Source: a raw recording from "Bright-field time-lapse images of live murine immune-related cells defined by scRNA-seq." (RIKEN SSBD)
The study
The depositors filmed single live mouse cells, then isolated each with an automated cell picker and profiled it by single-cell RNA sequencing, which gave its type. One set covers three cell lines (T cell, leukemia, hematopoietic progenitor); the other covers primary peripheral blood mononuclear cells (CD4+ T, CD8+ T and B cells).

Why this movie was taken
It is one of many recordings in the primary blood set, collected so that label-free images of live cells are paired with a sequencing-based identity. This cell was typed as a B cell. Greyscale bright field, one focal plane, Nikon Ti2-E inverted microscope, 20x objective; there is no reporter, and brightness is optical contrast that depends on focus. 30 frames, 1 min apart, 0 to 29 min. The crop is 32 x 32 µm, enlarged 4x (bicubic) to 400 x 400 px (0.08 µm per pixel), with fixed contrast and no frames dropped or averaged. The crop appears to be re-centred on the cell in each frame (inferred), so travel cannot be read from its position. Any other cell in view is of unknown type. No treatment, stimulus or control is recorded; medium, temperature and substrate are unknown. The recording was not chosen for what it shows and may be uneventful.

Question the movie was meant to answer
What do the outline, size and internal bright-field texture of this B cell look like over 29 min, and do they change?

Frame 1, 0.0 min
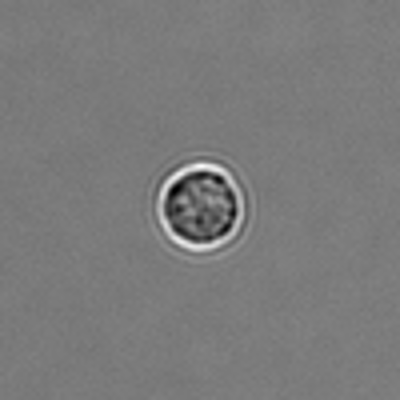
A single mouse B cell from blood is resting here as a near-sphere, about 6 to 7 µm across, which fits a small, unactivated lymphocyte; an activated blast would usually be larger. In such cells a compact nucleus fills most of the volume, leaving a thin shell of cytoplasm with a few mitochondria and vesicles. Beneath the membrane, an actin cortex pulled by myosin holds the cell round, while microvilli too fine to resolve here fold the surface. Circulating B cells normally stay quiescent and round until chemokines, adhesion or antigen bound to their receptor prompts them to polarise, crawl or spread.

This cell shows no leading edge, uropod or bleb. Its rim is smooth and continuous, with only a slight flattening on one side, so cortical tension appears nearly even and the membrane looks intact. The mottled interior probably combines clumped chromatin with overlying organelles, but unlabelled bright field cannot separate them, and focus alters the pattern.

With no recorded stimulus, the recording tests whether this B cell keeps its shape, size and internal texture over 29 minutes or spontaneously polarises, ruffles or deteriorates. One frame cannot say whether it is motile, and it has no visible neighbour to contact.

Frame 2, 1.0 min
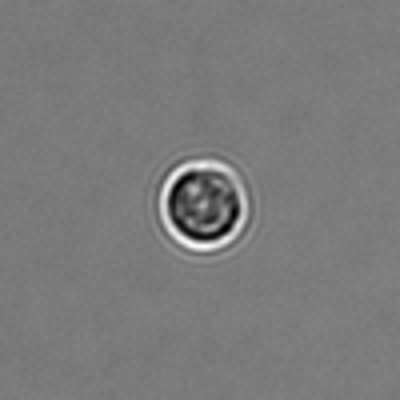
The B cell keeps its rounded, unpolarised form while it is probably being carried along passively. The faint texture of the background slides about 8.5 µm past the cell in this minute, more than one cell diameter, so either the cell moved or the stage drifted. No leading edge or uropod forms, so crawling is the less likely cause. The cortex still resists outward pushing by actin or internal pressure: the rim stays closed, with no protrusion or bleb.

The interior looks rearranged. The scattered mottling has given way to a few pale patches near the middle, partly encircled by a curved pale band, and the peripheral dark zone is broader along much of the cell edge. Chromatin is unlikely to reorganise this much in a minute in a quiescent lymphocyte. More likely, a loosely attached cell rolled or tilted, presenting another side of its nucleus and organelles, while mitochondria and vesicles shifted in the thin cytoplasm. A small change in focus could also contribute, since the bright rim thickened at the same time; for that reason the slightly larger outline is not evidence of swelling.

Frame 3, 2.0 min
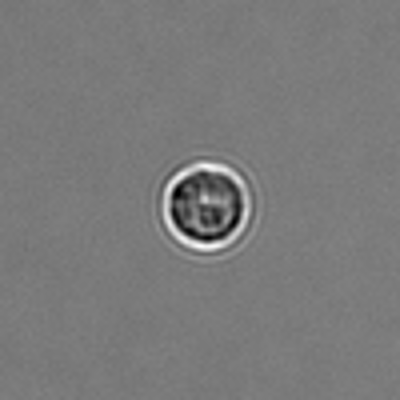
The B cell remains round and unpolarised, but its contents have shifted again and its surface is slightly less even. One flank now looks flatter, meeting the neighbouring curve at a shallow corner. This could be a small local difference in cortical tension or a patch of membrane folds. It is well under a micrometre, and no lamellipodium or bleb grows from it, so it is not yet evidence of polarisation.

Inside, a compact pale spot with a short band to one side now borders a cluster of dark patches, while a pale arc still lies near the same edge as a minute ago. Meanwhile the background slips another 7 to 8 µm past the cell, still fitting passive drift or stage movement. Rolling that far without slipping would turn the cell by more than 120 degrees, so if the arc is a real structure, its persistence means the cell slid or floated, perhaps tilting slightly while organelles jostled around the nucleus; the arc could also be an optical edge effect. The outline's size is nearly unchanged, giving no sign of swelling or shrinkage.

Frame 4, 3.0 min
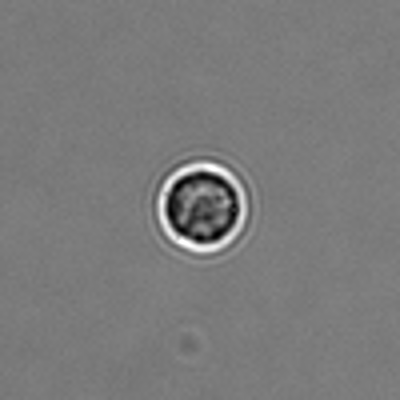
The B cell has lost the shallow corner noted a minute ago, so that unevenness was a passing surface fluctuation or a feature that turned out of view, not the start of polarisation. That flank is evenly curved again, and only a slight flattening shows elsewhere on the rim. The cortex still holds the cell near-spherical, with no protrusion or bleb and almost the same diameter, so there is no sign of net volume change.

The cell keeps its relative drift, moving about 6.5 µm against the background texture in this minute without a leading edge. The interior has been re-patterned once more: the compact pale spot is gone, and a pale arch now wraps a darker centre inside a more continuous dark periphery. The pale arc near the edge has not clearly persisted, which weakens my earlier argument against a larger roll. Tilting or rolling of a loosely held cell now seems the simplest account, since a simple rotation within the image plane would keep the pattern recognisable and this does not. Organelle movement or a focus shift remains possible.

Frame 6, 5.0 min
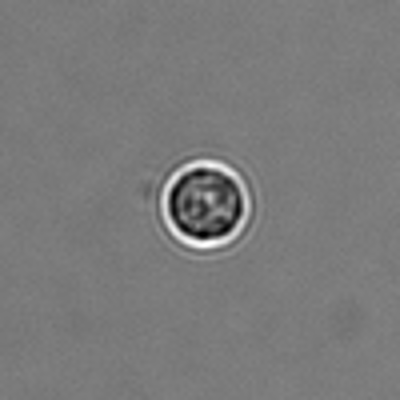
The B cell is still holding a resting, near-spherical shape while it drifts and the view of its interior keeps changing. The slight flattening seen at 3 minutes has evened out by 4 minutes and does not return. No protrusion or bleb forms, and the diameter is essentially constant, so cortical tension and volume control still appear balanced.

Inside, the pale arch around a darker centre gives way to finer, lower-contrast mottling at 4 minutes, then to a pale central spot bordered by dark patches. Neither pattern is clearly a turned version of the one before. Such repeated change without change in outline fits passive rolling or tilting of a loosely held cell, with organelles probably also jostling around the nucleus. It does not look like a progressive change such as activation or chromatin condensation, although small focus shifts could contribute.

A faint speck passes close by the cell, shifting about 6 µm a minute in step with the background texture. The speck therefore belongs to that background and is not a free particle diffusing near the cell; the cell is moving past it, or the stage is drifting.

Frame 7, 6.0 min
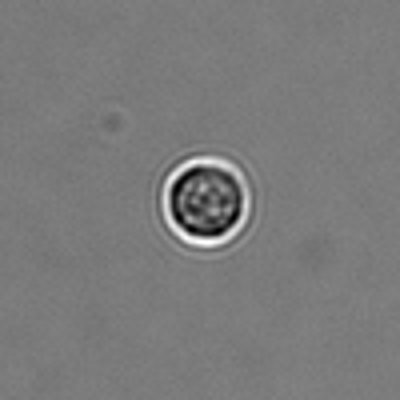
The B cell was probably carried or rolled passively over this minute, not crawling. The faint speck beside it and a second blurred patch on the far side, if each is the same object in both frames, shift by nearly the same distance and direction, about 6 µm relative to the cell. Independent Brownian particles would rarely match like that. The simplest reading is that the cell moved past a fixed background, though shared fluid flow past a stationary cell, or stage drift if the marks lie in the optics, would look the same.

Crawling B cells can reach such speeds, but they usually polarise, and this one shows no leading edge or uropod. Rolling that far without slipping would turn a 7 µm cell by roughly 100 degrees, enough to replace the pale central spot with the finer mosaic now seen. The outline has slight, shallow facets like the earlier passing ones, and size is unchanged, so the cortex still holds the cell round.

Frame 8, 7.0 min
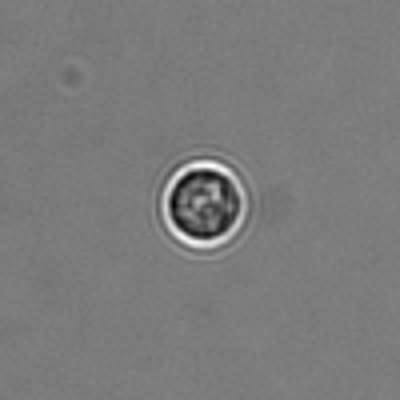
The B cell probably kept drifting or rolling passively. The speck and the blurred patch again shift together, by about 5 µm relative to the cell, while their spacing stays nearly constant. This strengthens the case that both belong to one background moving relative to the cell, though stage drift or shared flow could still explain it. The cell remains round with no leading edge or uropod, so nothing points to crawling. The slight facets at 6 minutes have softened, again suggesting passing surface fluctuations. Its outline looks about 0.25 µm narrower, but the bright rim thins and dims at the same moment, so a change in focus or height explains this better than loss of volume.

Inside, the fine mosaic gives way to broader pale patches and an off-centre dark band, with a narrow grey crescent containing a pale spot between it and the cell edge. If the band marks the nuclear border, turning may have brought a thicker pocket of cytoplasm, perhaps with organelles, into profile. An oblique membrane fold or a focus change could look similar; one frame cannot establish true asymmetry.

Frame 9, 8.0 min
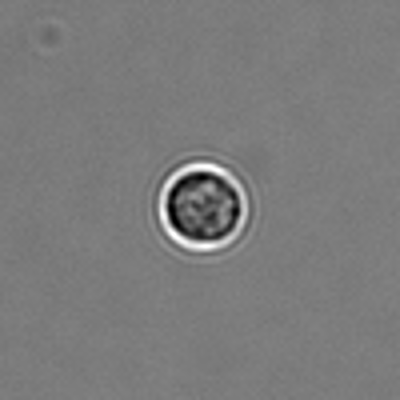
The B cell still looks passively carried rather than crawling, and the asymmetry suspected a minute ago has not lasted. The dark band and narrow crescent with its pale spot are gone. In their place, pale mottling reaches close to that edge, with only a small dark patch at the rim. A stable pocket of cytoplasm could have rolled out of view, while a membrane fold or focus effect would vanish just as easily, so the crescent is not evidence of polarisation.

The speck shifts by about 4 µm relative to the cell, less than in the last two intervals, and the second patch, now very faint, appears to move similarly. Rolling that far without slipping would turn the cell by roughly 65 degrees, enough to change the view of its nucleus and organelles.

One flank has flattened slightly, probably another small fluctuation in the cortex or a facet turned into profile. No protrusion or bleb grows there, and the slightly wider bright rim is too small a change to show swelling.

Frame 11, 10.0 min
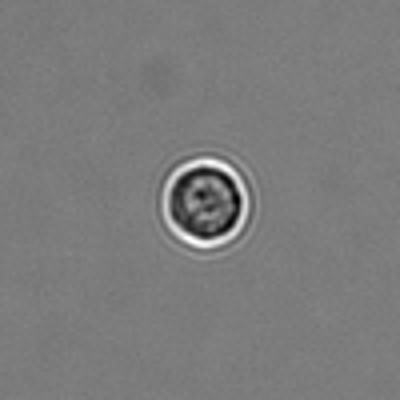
The B cell probably keeps drifting or rolling passively, still round and without a leading edge or uropod. The speck all but leaves view by 9 minutes, but the faint second patch, if it is the same one, passes close by the cell and moves about 4 µm, then about 6 µm, relative to it. Its heading stays broadly similar, which favours ongoing relative drift, though stage movement or flow remains possible.

The interior changes at each step, as turning would produce: separate dark patches around a pale centre at 9 minutes, then a pale arc around two dark spots, with a broader grey crescent along one flank. That crescent recalls the one at 7 minutes, so the nucleus may sit off-centre and come into profile intermittently; folds or focus could mimic this.

A shallow notch at 9 minutes is gone by 10, leaving slight, blunt corners elsewhere. The cortex seems to fluctuate locally while still holding the cell round, with no bleb or clear volume change.

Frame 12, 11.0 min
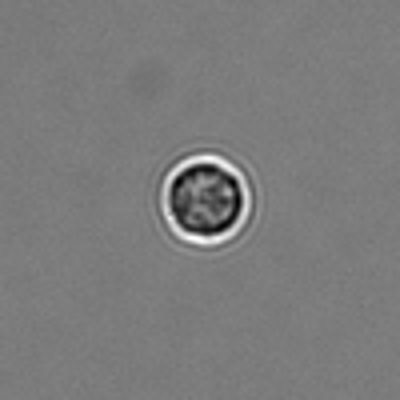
The B cell's interior has been rearranged again even though the cell barely travelled, so rolling along the surface cannot easily explain this step. If the faint patch is the same object, it moves only about 1 µm relative to the cell, against 4 to 6 µm in earlier minutes. Rolling without slipping would then turn the cell by only about 20 degrees, yet the pale arc around two dark spots has given way to branching pale patches with a small bright spot near one edge. The cell may be turning in place, or its organelles may be jostling around the nucleus; focus could add to the change. My earlier link between travel and turning is therefore weaker.

The outline is slightly more uneven, with a shallow dent on one flank and a tiny kink in the rim nearly opposite. These are probably local cortical fluctuations or membrane folds. No protrusion or bleb forms, and the diameter is essentially unchanged, so the cell still looks intact and unpolarised.

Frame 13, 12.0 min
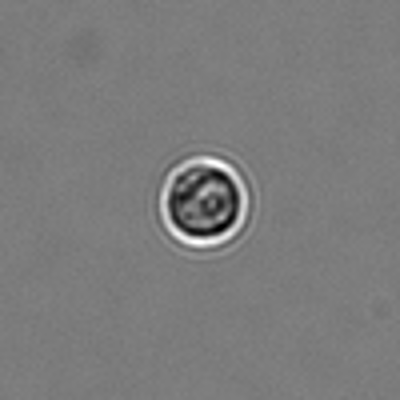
The B cell again shows an eccentric interior while staying round, which strengthens the idea that its nucleus sits off-centre and swings in and out of profile. A dark oblique band now cuts off a crescent with a pale streak along one flank, as similar crescents did at 7 and 10 minutes. A recurring crescent fits a thicker pocket of cytoplasm, perhaps with mitochondria, better than a one-off fold, though focus could still mimic it.

Beyond the band, a dark ring about 2 µm wide surrounds a pale spot. It could be a nucleolus rimmed by dense chromatin, or a vesicle and its diffraction ring; bright field cannot say which.

The faint patch, if the same one, shifts nearly 6 µm relative to the cell, so drift appears to have resumed and turning is again plausible. The earlier dent and kink are gone, leaving only slight flattening beside the crescent. Size is unchanged, and no leading edge or bleb forms.

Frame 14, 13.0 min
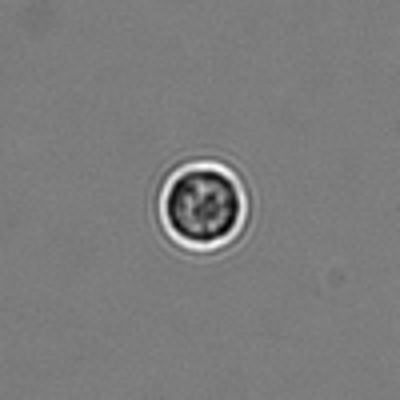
The B cell most likely drifted passively again. The faint patch and a second speck that has come into view on the far side both shift about 4.5 µm relative to the cell, in the same direction and with constant spacing. As at 6 and 7 minutes, this paired motion argues against independently diffusing particles, though stage drift or shared flow still fits. The cell shows no leading edge or uropod to suggest crawling.

The dark band and eccentric crescent have disappeared, leaving pale patches around a central dark cluster with a narrow dark spoke reaching the periphery. This fits an off-centre nucleus turning out of profile. However, the cluster lies close to where the dark ring was; if they are the same structure, a large roll is less likely, and a tilt, organelle movement or focus change may explain more.

A tiny kink in the rim near the spoke is probably another surface fold or cortical fluctuation. The diameter is unchanged and no bleb forms, so volume control and the cortex appear intact.

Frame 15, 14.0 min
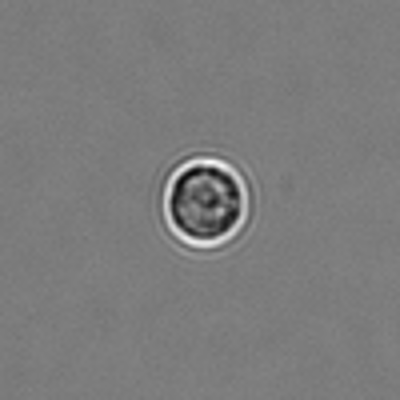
The B cell has kept a dark ring around a pale spot near its centre, much like the ring at 12 minutes and, less distinctly, the dark cluster at 13, even though it went on drifting. The faint speck on the far side and the background texture shift together by about 8 µm relative to the cell in this minute. Rolling that far without slipping would turn the cell by well over a third of a revolution. If the ring is one structure, such as a nucleolus bordered by dense chromatin, the cell slid or floated instead, perhaps tilting or spinning about the viewing axis. A near-spherical cell can also focus light into a central spot and ring, so identity is unproven.

The spoke has gone, and a pale spot now lies beside the ring, while pale material interrupts the dark periphery along one flank. Mitochondria or vesicles in the cytoplasm could produce this, as could a membrane fold. That flank is slightly flattened, making the cell faintly oval, but by only a tenth or two of a micrometre, with no protrusion, bleb or uropod. The cortex still holds it unpolarised.

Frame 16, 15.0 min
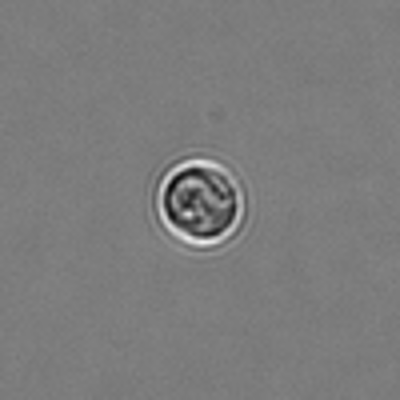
The B cell has swung its eccentric side back into profile, the fourth time in 15 minutes, so this is probably a lasting feature of the cell and not a chance fold. A dark oblique band again cuts off a crescent along one flank, now with a thin pale streak inside it. An off-centre or indented nucleus beside a thicker pocket of cytoplasm would give this view intermittently as the cell turns, though a membrane fold or focus could still mimic it.

The dark ring has given way to an irregular dark patch beside a compact bright spot, so the cell probably turned more here than from 12 to 14 minutes. The spot could be a vesicle or a lensing effect. The speck that first appeared on the far side at 12 to 13 minutes now lies close to the cell, having shifted nearly 8 µm relative to it together with the background. Since a similar drift a minute earlier left the ring in place, distance travelled does not by itself tell how far the cell turned.

The flank opposite the crescent is slightly flattened, almost dented, as in earlier passing fluctuations. Size is nearly unchanged and no protrusion, bleb or uropod forms.

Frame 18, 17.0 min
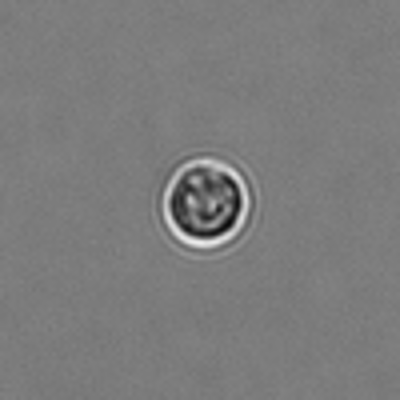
The B cell keeps presenting a different interior without changing its basic form, and its eccentric crescent turns out of profile within a minute. By 16 minutes two pale patches lie either side of a dark band, and by 17 a pale arc curves around a dark, hooked patch near one flank. This fits more turning or tilting, with organelle movement or focus contributing.

The speck shifts about 10 µm relative to the cell by 16 minutes, then leaves view, and the background texture slips a further 7 µm by 17. Rolling the first stretch without slipping would turn the cell nearly half a revolution, yet a compact pale spot stays close to its 15-minute position. If that spot is one structure, the cell slid or floated more than it rolled, though lensing could mimic it.

The dent seen at 15 minutes smooths out, and by 17 a slight shoulder on another flank makes the cell faintly oval. That remains within earlier cortical fluctuations, with no protrusion, bleb or convincing swelling.

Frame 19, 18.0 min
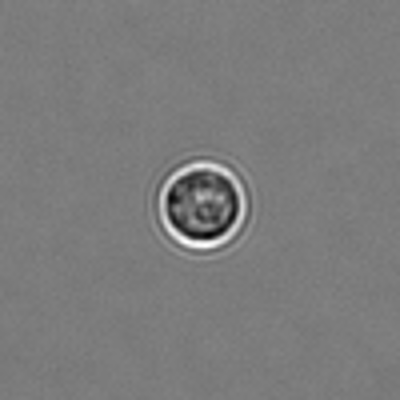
The B cell has rounded up again, and its interior may have tilted only modestly this minute instead of rolling far. The slight shoulder and faint ovalness at 17 minutes are gone without a clear change in overall size, so they were another passing cortical fluctuation or a facet turned out of view.

Inside, a dark ring about 2 µm across with a small pale centre now lies close to where the hooked dark patch was, and a fainter pale band still borders it on the same side. If these are the same structures, a small tilt or focus shift could have opened the hook into a ring. The ring resembles the one at 12 and 14 minutes, which modestly favours a lasting structure such as a nucleolus rimmed by dense chromatin. A vesicle, or lensing by the round cell, remains possible.

The new pale patches beside it could be organelles over the nucleus. The cell still drifted about 7 µm against the background texture, a distance that would turn it by roughly 120 degrees if it rolled without slipping; a mere tilt would therefore mean that it slid or floated. No protrusion or bleb forms.

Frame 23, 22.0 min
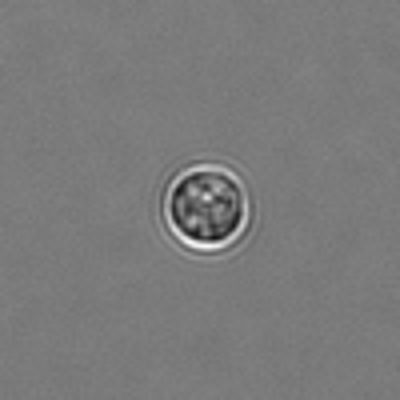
The B cell probably slid or floated without rolling from 18 to 21 minutes, then turned more abruptly, or changed focus, by 22. It drifted about 24 µm against the background in those three minutes, more than one full turn if it had rolled. Yet a dark central patch capped by a pale band keeps roughly the same place, and from 19 to 20 the interior changes least of any minute so far. Meanwhile the eccentric crescent returns at 19, streaked and cut off by a dark band. At 20 it lies slightly farther around the same flank, and by 21 it is gone. Lasting two frames in succession, it fits an off-centre or indented nucleus beside organelle-bearing cytoplasm tilting through profile better than a one-off fold, though folds remain possible.

By 22 minutes, after another 9 µm of drift, a compact bright spot amid finer mottling replaces the patch. The rim thins and the outline narrows slightly at the same time, so a focus or height change probably contributes and this is not evidence of shrinkage. The dark ring at 18 did not persist as a ring, which weakens the nucleolus reading. Flank flattening stays slight and passing, with no protrusion, bleb or uropod.

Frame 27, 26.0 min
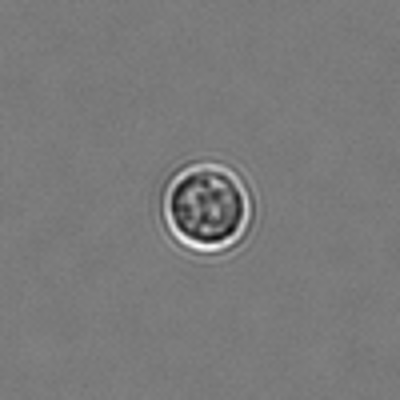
The B cell briefly pushed out, or turned into profile, a low bulge on one flank at 23 minutes, the most bleb-like feature so far. A stretch of surface about 3 to 4 µm wide stands a few tenths of a micrometre proud between two kinks. Its rim looks dim, but that flank is dimmer in most frames, so the dimness is probably optical. By 24 minutes the flank is smooth again.

In other cells, a bleb forms where membrane detaches from the cortex or the cortex weakens locally, and is usually retracted over a minute or two as a rebuilt cortex contracts (PMC4632591). That timing would fit, but one frame shows neither growth nor retraction. A broad membrane fold or the eccentric cytoplasmic pocket seen edge-on could look the same; the pale streak inside the flank modestly favours the pocket.

The interior then passes from coarse dark patches to finer mottling at 25 minutes and patches around a pale centre at 26, again fitting turning or focus shifts, while the cell drifts on at 5 to 8 µm a minute. A blunt corner at 25 also fades. With size nearly unchanged and no repeated bulging, neither polarisation nor deterioration is evident.

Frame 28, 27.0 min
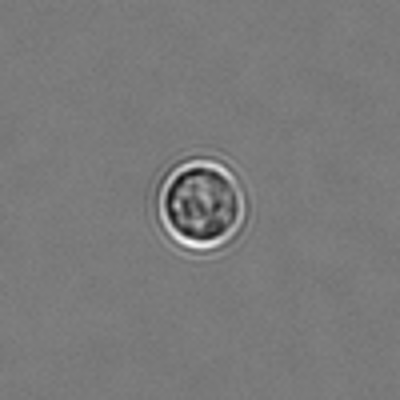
The B cell stays round and intact while its interior is rearranged once more, and the low bulge of 23 minutes has not returned. Its rim is smooth and closed, with only a faint flattening along one flank, and its diameter is unchanged. A cell losing cortical integrity would be expected to bulge repeatedly or swell, so a single passing membrane event or a turn into profile remains the better reading of that bulge.

Inside, the scattered dark patches of a minute ago give way to short dark streaks beside a pale spot near the edge, and a grey patch about 1.5 µm wide now interrupts the dark periphery. That patch could be the eccentric cytoplasmic pocket seen obliquely, but it lacks the dark band that cut off the earlier crescents. A second pale spot near the margin keeps almost the same place; if it is one organelle, the cell tilted or its contents jostled without a large roll. It would then have slid or floated, because it drifted about 8 µm against the background texture in the same minute. Focus could also contribute.

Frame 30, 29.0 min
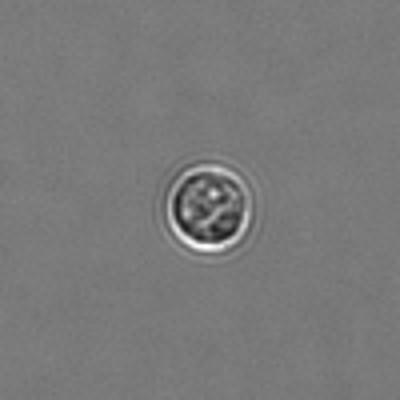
The B cell swings its eccentric side into profile once more, then turns it away, still round and unpolarised as the recording ends. At 28 minutes a dark, broken band cuts off a grey crescent along one flank, with a small kink where the band meets the edge. Crescent and kink recall the low bulge of 23 minutes and weakly favour a slightly protruding cytoplasmic pocket beside the nucleus, though a shallow bleb or fold remains possible. A dark central patch with a tiny pale centre also returns, encircled by a pale arc.

By 29 minutes the crescent is gone, and a compact bright spot and an oblique pale streak, perhaps organelles or a nuclear fold, replace the ring. Turning, with some focus change, explains this more readily than chromatin reorganisation.

The cell drifts 7 to 10 µm in each of these last minutes and ends about 190 µm from its start relative to the background, along an almost straight path. It never formed a leading edge, so passive transport or stage drift is likelier than crawling. Its outline fluctuates only slightly; it looks about 2% narrower late on, with a dimmer rim, which suggests focus or height more than shrinkage. Its texture changes repeatedly without a trend. That fits a quiescent, loosely held B cell, with no visible activation or deterioration.

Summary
This mouse B cell behaves like a quiescent lymphocyte that is only loosely held. Its actin-myosin cortex presumably keeps it round around a nucleus that, in such cells, fills most of the volume. From 0 to 29 min it stays near-spherical, about 6.4 µm across, with no leading edge, uropod or sustained protrusion. Slight facets, dents and kinks come and go within a minute or two, and one low bulge at 23 min is gone by 24.

The cell moves steadily against a fixed background: about 7 µm a minute on average (1 to 10), ending some 190 µm from its start on a nearly straight path. Passing marks at 3 to 16 min move exactly with that background. Two other cells from this plate and one from another drift the same way at other speeds, while a B cell on a further plate stays put. A shared cause, such as flow or stage drift, is therefore likelier than crawling.

The interior changes almost every minute, without a trend. A crescent cut off by a dark band appears at 7, 10, 12, 15, 19 to 20 and 28 min, probably an off-centre nucleus and thicker cytoplasm turning into profile. From 18 to 21 min some features hold their place while the cell travels 24 µm, so it slid or floated there instead of rolling. Focus shifts probably add to the changes.

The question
Outline and size are answered clearly within the optical limits: the cell is nearly round throughout, with outline fluctuations of 0.2 µm or less and no convincing swelling or shrinkage. It looks about 2% narrower in the last minutes, and briefly at 7 min, but the rim dims and thins along with it, so focus or height is the likelier cause.

Texture is answered only in part. It plainly changes, from scattered mottling (0) to a fine mosaic (6), a banded crescent and ring (12), an arc around a dark hook (17), and a bright spot with an oblique streak (29). The movie cannot say how much is turning, organelle movement or focus. It shows no activation or deterioration, but a few cells cannot represent B cells generally.

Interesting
1. The eccentric crescent recurs through the movie. It could mark a nuclear indentation or a cytoplasmic pocket, perhaps holding mitochondria and the centrosome, which in resting lymphocytes is tethered to the nucleus by actin (PMC4802043). Confidence is moderate that it is a lasting structure and low about its identity. DNA, mitochondrial and centrosome dyes with fast z-stacks would test this.

2. The low bulge at 23 min is partly echoed by a kink beside the crescent at 28 min. It could be a brief bleb or the pocket seen edge-on, and neither is clearly favoured; the dim rim there is no help, because that flank is dim in most frames. Imaging membrane and cortical actin every few seconds, with and without a myosin inhibitor, would separate growth and retraction from turning.

3. Texture change does not follow travel: it is large at 11 min after 1 µm of drift and smallest from 19 to 20 min during 7 µm. A B cell from another plate that stays in place is also re-patterned within minutes, so rolling along the surface is not needed. The cell may turn in place, or its organelles may move actively; confidence is low. Tethering cells gently, adding surface beads to track rotation, and comparing ATP-depleted cells at locked focus would distinguish these.

